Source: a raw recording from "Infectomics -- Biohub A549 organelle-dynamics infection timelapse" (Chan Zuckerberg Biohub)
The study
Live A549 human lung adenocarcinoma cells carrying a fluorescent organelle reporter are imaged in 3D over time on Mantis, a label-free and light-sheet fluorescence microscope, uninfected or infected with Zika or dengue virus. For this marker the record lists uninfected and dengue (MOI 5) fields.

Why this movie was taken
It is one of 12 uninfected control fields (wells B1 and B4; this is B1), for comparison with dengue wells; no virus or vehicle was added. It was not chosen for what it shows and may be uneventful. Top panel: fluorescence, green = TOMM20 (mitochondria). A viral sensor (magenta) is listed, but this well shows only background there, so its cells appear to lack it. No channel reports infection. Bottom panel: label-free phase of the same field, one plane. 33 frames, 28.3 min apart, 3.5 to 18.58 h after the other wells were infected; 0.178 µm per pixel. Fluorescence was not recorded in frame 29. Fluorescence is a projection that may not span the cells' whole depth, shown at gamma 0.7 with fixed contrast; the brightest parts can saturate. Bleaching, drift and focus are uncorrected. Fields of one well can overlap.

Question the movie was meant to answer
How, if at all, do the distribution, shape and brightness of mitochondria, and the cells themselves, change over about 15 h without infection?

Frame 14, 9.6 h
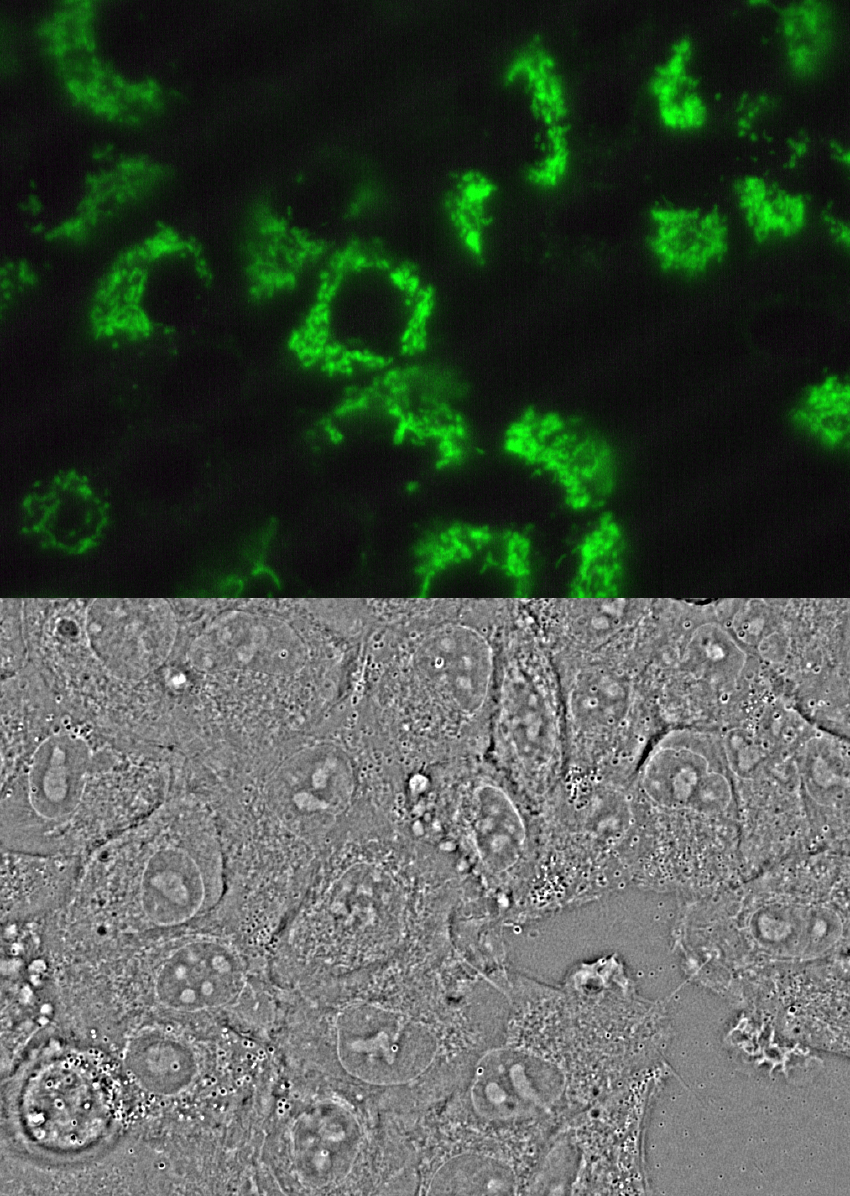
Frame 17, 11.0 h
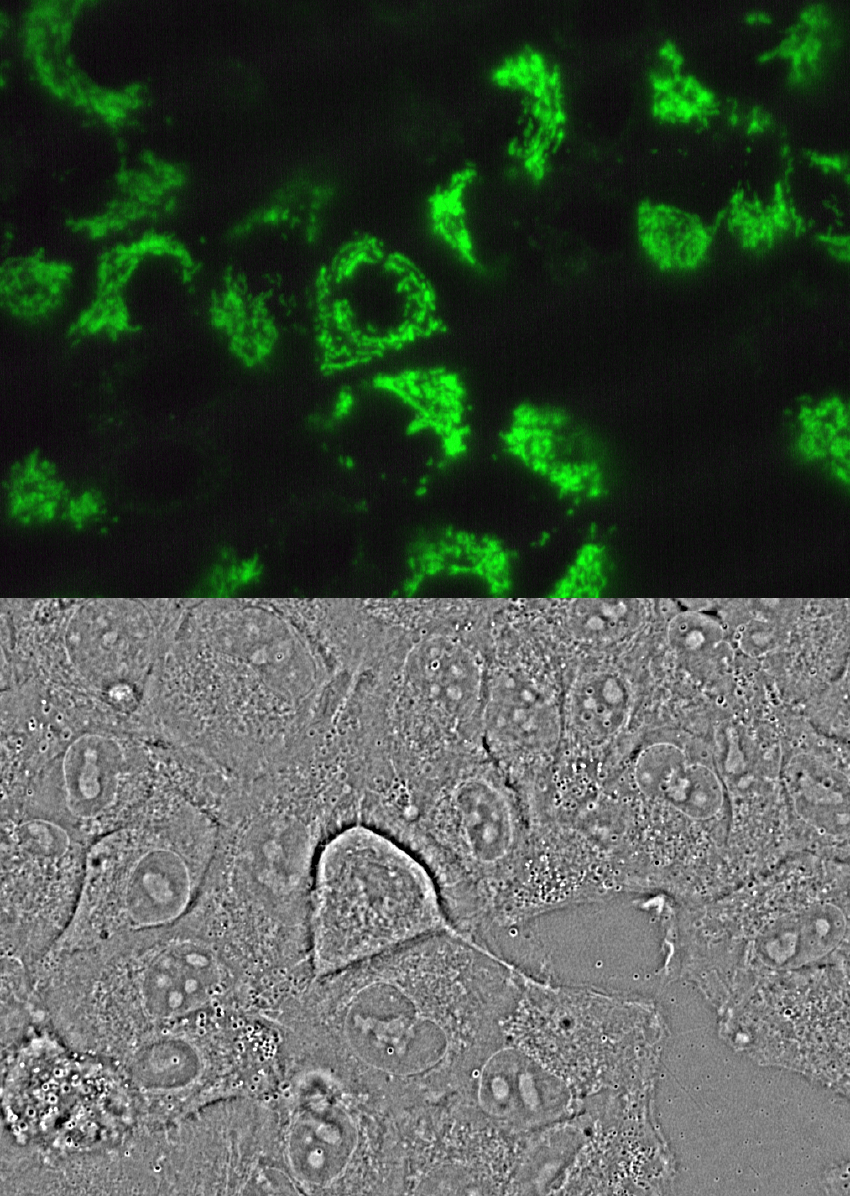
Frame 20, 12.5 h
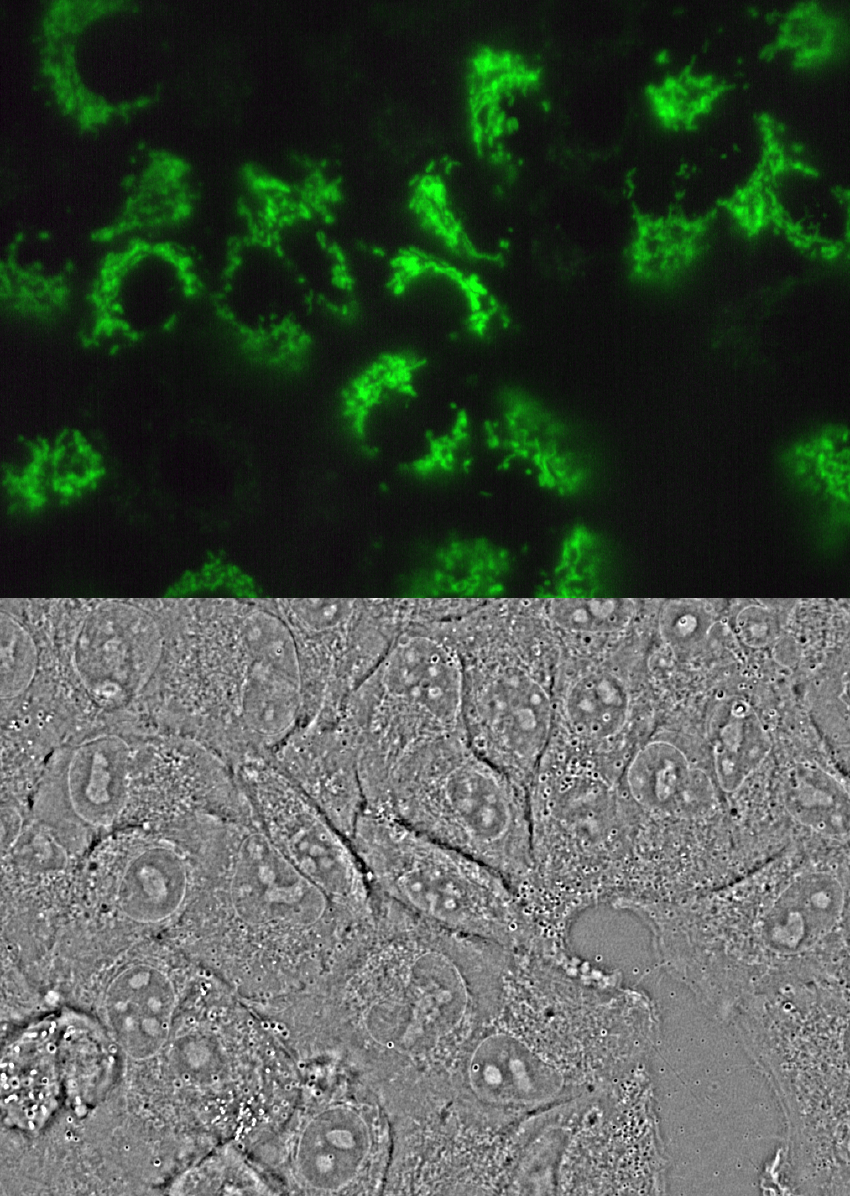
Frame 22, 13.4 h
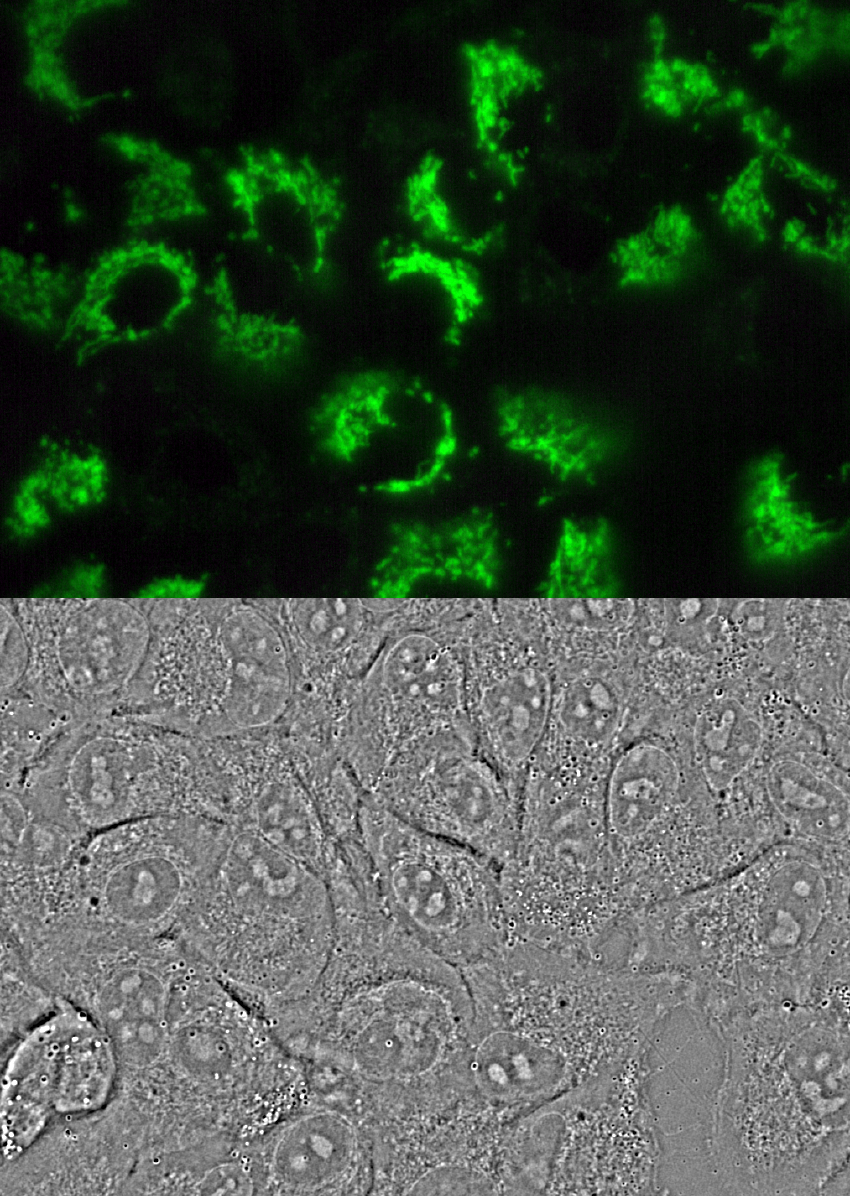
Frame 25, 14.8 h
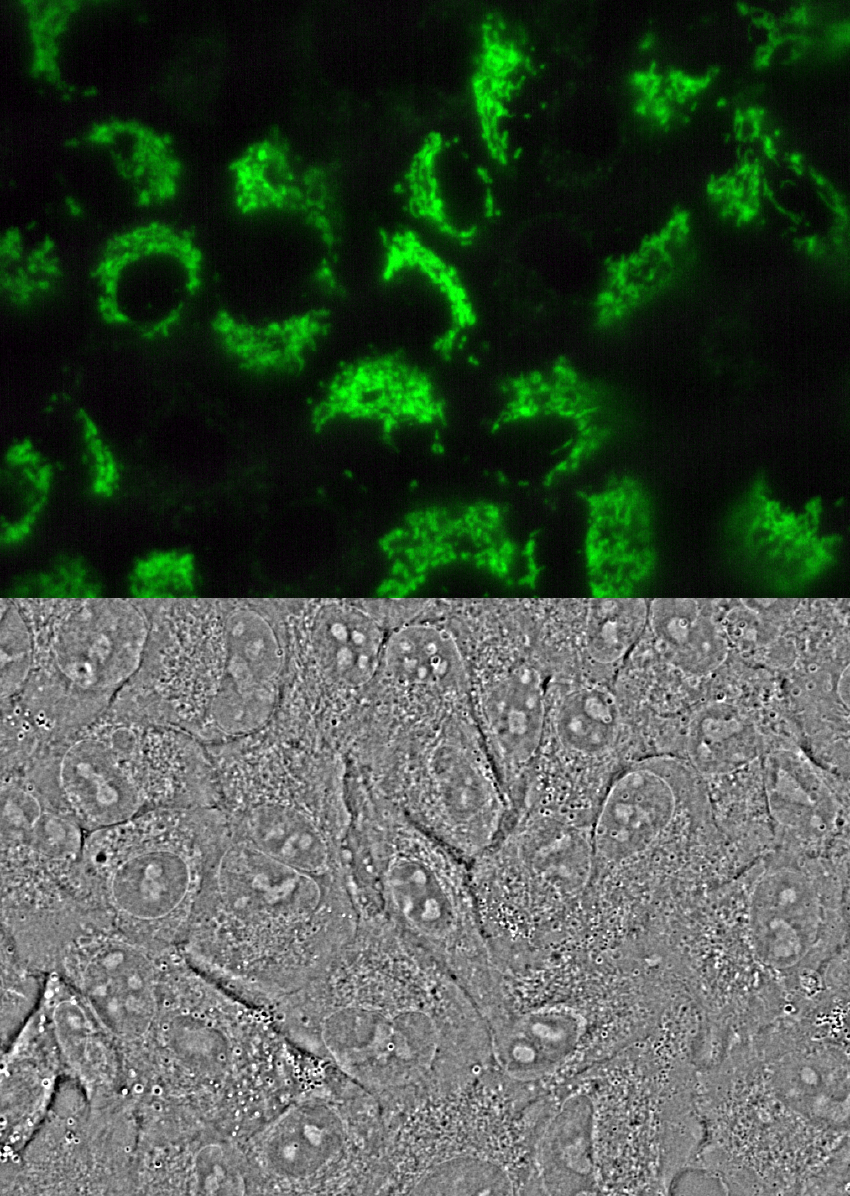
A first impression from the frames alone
Prolonged rounding, very slow respreading and a lobed daughter nucleus in one lineage. The granular cell stays round from 8.2 to 9.6 h. Two bodies lie side by side by 10.1 h, re-round at 11.5 h and become narrow flat cells only by 14.8 h. The inner one has a bilobed nucleus from about 16.2 h that persists to the end. The other two dividing cells go from flat to two cells within about an hour. A delayed mitosis with a segregation error or failed nuclear reassembly would link all three features. Stress linked to the heavy granule load is an alternative.

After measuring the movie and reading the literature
One slow cell division with an indented nucleus
One uninfected lung cancer cell stayed round somewhat longer than 18 other dividing cells and its daughters were slow to flatten, but slow flattening and indented nuclei also occur without long rounding, so a faulty division is not shown.

The test that matters most cannot be run: there is no DNA marker and only one phase plane, so a segregation or nuclear-envelope error can be neither seen nor excluded. This is one lineage, chosen after viewing.

The granular cell does divide. Its mitochondria are a one-sided crescent at frame 10, dispersed at frames 12-13, a ring with a dark centre at frame 14 and two masses at frame 15. No second body was present before.

The outline is round for four frames. At 28-min intervals that means 1.4 to 2.4 h, with a mitosis-like mitochondrial pattern for only three frames. In 18 other divisions in five control movies I counted one to three round frames, mostly one. The index is the longest of 19, but one comparator's bounds overlap it. Published mitoses average about 45 min, so slow is fair; faulty is not shown.

The daughters stay high-edged until about 14.3-14.8 h. Of five comparison pairs followed, two were similarly slow: one in the same well, after a short rounding, and one in well B4. Three were faster. A numerical edge measure did not separate the cases, so this part rests on viewing. Crowding is a plausible but untested cause.

The inner daughter's nucleus is indented at frame 30 and still at frame 33. At frame 30, 4 of about 26 other assessable nuclei are clearly notched or two-lobed, one of which may be two overlapping nuclei. Against an incidental reading, only 1 of 8 assessable daughters of short-rounding divisions was notched. That one came from the slow-spreading pair in the same well, so slow spreading and a notched daughter can occur without long rounding, and may or may not be related to each other. Crumpled and lobulated nuclei are reported in A549.

Could the imaging have produced it? The green projection cannot readily turn one mass into two in a single step, and phase agrees. The half-hour interval limits every duration. A single phase plane could exaggerate or hide the notch, and it explains part of the apparent 're-rounding'.

The features are therefore mostly there, but a shared mitotic defect is not supported. Granule stress has no better support: the equally granular neighbour stays flat with a rounded nucleus. The record has no paper and reports nothing on this. I rate it an ordinary division at the slow end. What remains new is only the coincidence of three known kinds of variation in one lineage.

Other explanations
A. Delayed mitosis with segregation error or failed nuclear reassembly. For: longest rounding (1 of 19), notched daughter, 1 of 8 notched among comparison daughters. Against: a notched daughter and slow spreading also follow a short rounding; timing overlaps the slowest comparator; apparently one nuclear outline. Not testable here. About 15 %.

B. Stress or granule load. For: the cell is granule-rich. Against: the equally granular neighbour stays flat with a rounded nucleus; the inner daughter survives to the end. No stress marker. About 10 %.

C. Two pre-existing cells or overlap. Against: one mass becomes two between frames 14 and 15, with no second body beforehand. Under 3 %.

D. The notch alone is a single-plane effect. It recurs in frames 30 and 33, so it is not pure noise; 3D shape untested. Could hold together with the best explanation.

E. Lobed already in the mother. Cannot tell; a faint oval is seen at frames 8-10.

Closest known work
Nearest: PMC5077699 (opened, passages): mitosis averages about 45 min in seven human and mouse lines, low variability. Same: most comparators here have one round frame. Differs: the passages read do not name A549; cell-cycle reporters rather than outline. By it, the index is long.

PMC11647624 (opened, passages): counts crumpled and lobulated nuclei in A549 and MDA-MB-231, linked to vimentin. Same: indented nuclei in this line. Differs: fixed cells, A549 counts in a TGF-beta experiment, no lineages.

PMC7614879 (opened, passages): Ras-V12 speeds respreading and makes it asymmetric in 37 % of divisions. Same: respreading varies. Differs: MCF10A, minutes, opposite direction overall.

PMC6548778 (abstract only): peroxide in mitosis alters nuclear shape through envelope reassembly. Closest to the first reader's idea; imposed stress.

PMC12550545 (abstract only): review of mitotic duration and cell fate.

Left as new: only the coincidence of the three features in one lineage, an anecdote.

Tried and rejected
Dark-edge spreading index: overlapped between index and comparators, contaminated by granules and neighbours; not used as support.

Field overlap by cross-correlation: only near-zero shifts, correlation 0.04-0.07, probably a fixed pattern; self-test recovered 400 px. No second view of the lineage was found in the two B1 movies.

Persistently round cell at lower left of field_B_1_001001: nucleus with nucleoli throughout, so a rounded interphase cell. Roundness alone does not prove mitosis.

First-draft claim of seven lobed neighbours: replaced by a count.

Frames 5 and 19 are out of focus in green and frame 29 has none; no green claim rests on them. No search hit gave an A549 rounding-time distribution.

Counts of round frames and notched nuclei are one observer's, not blinded.

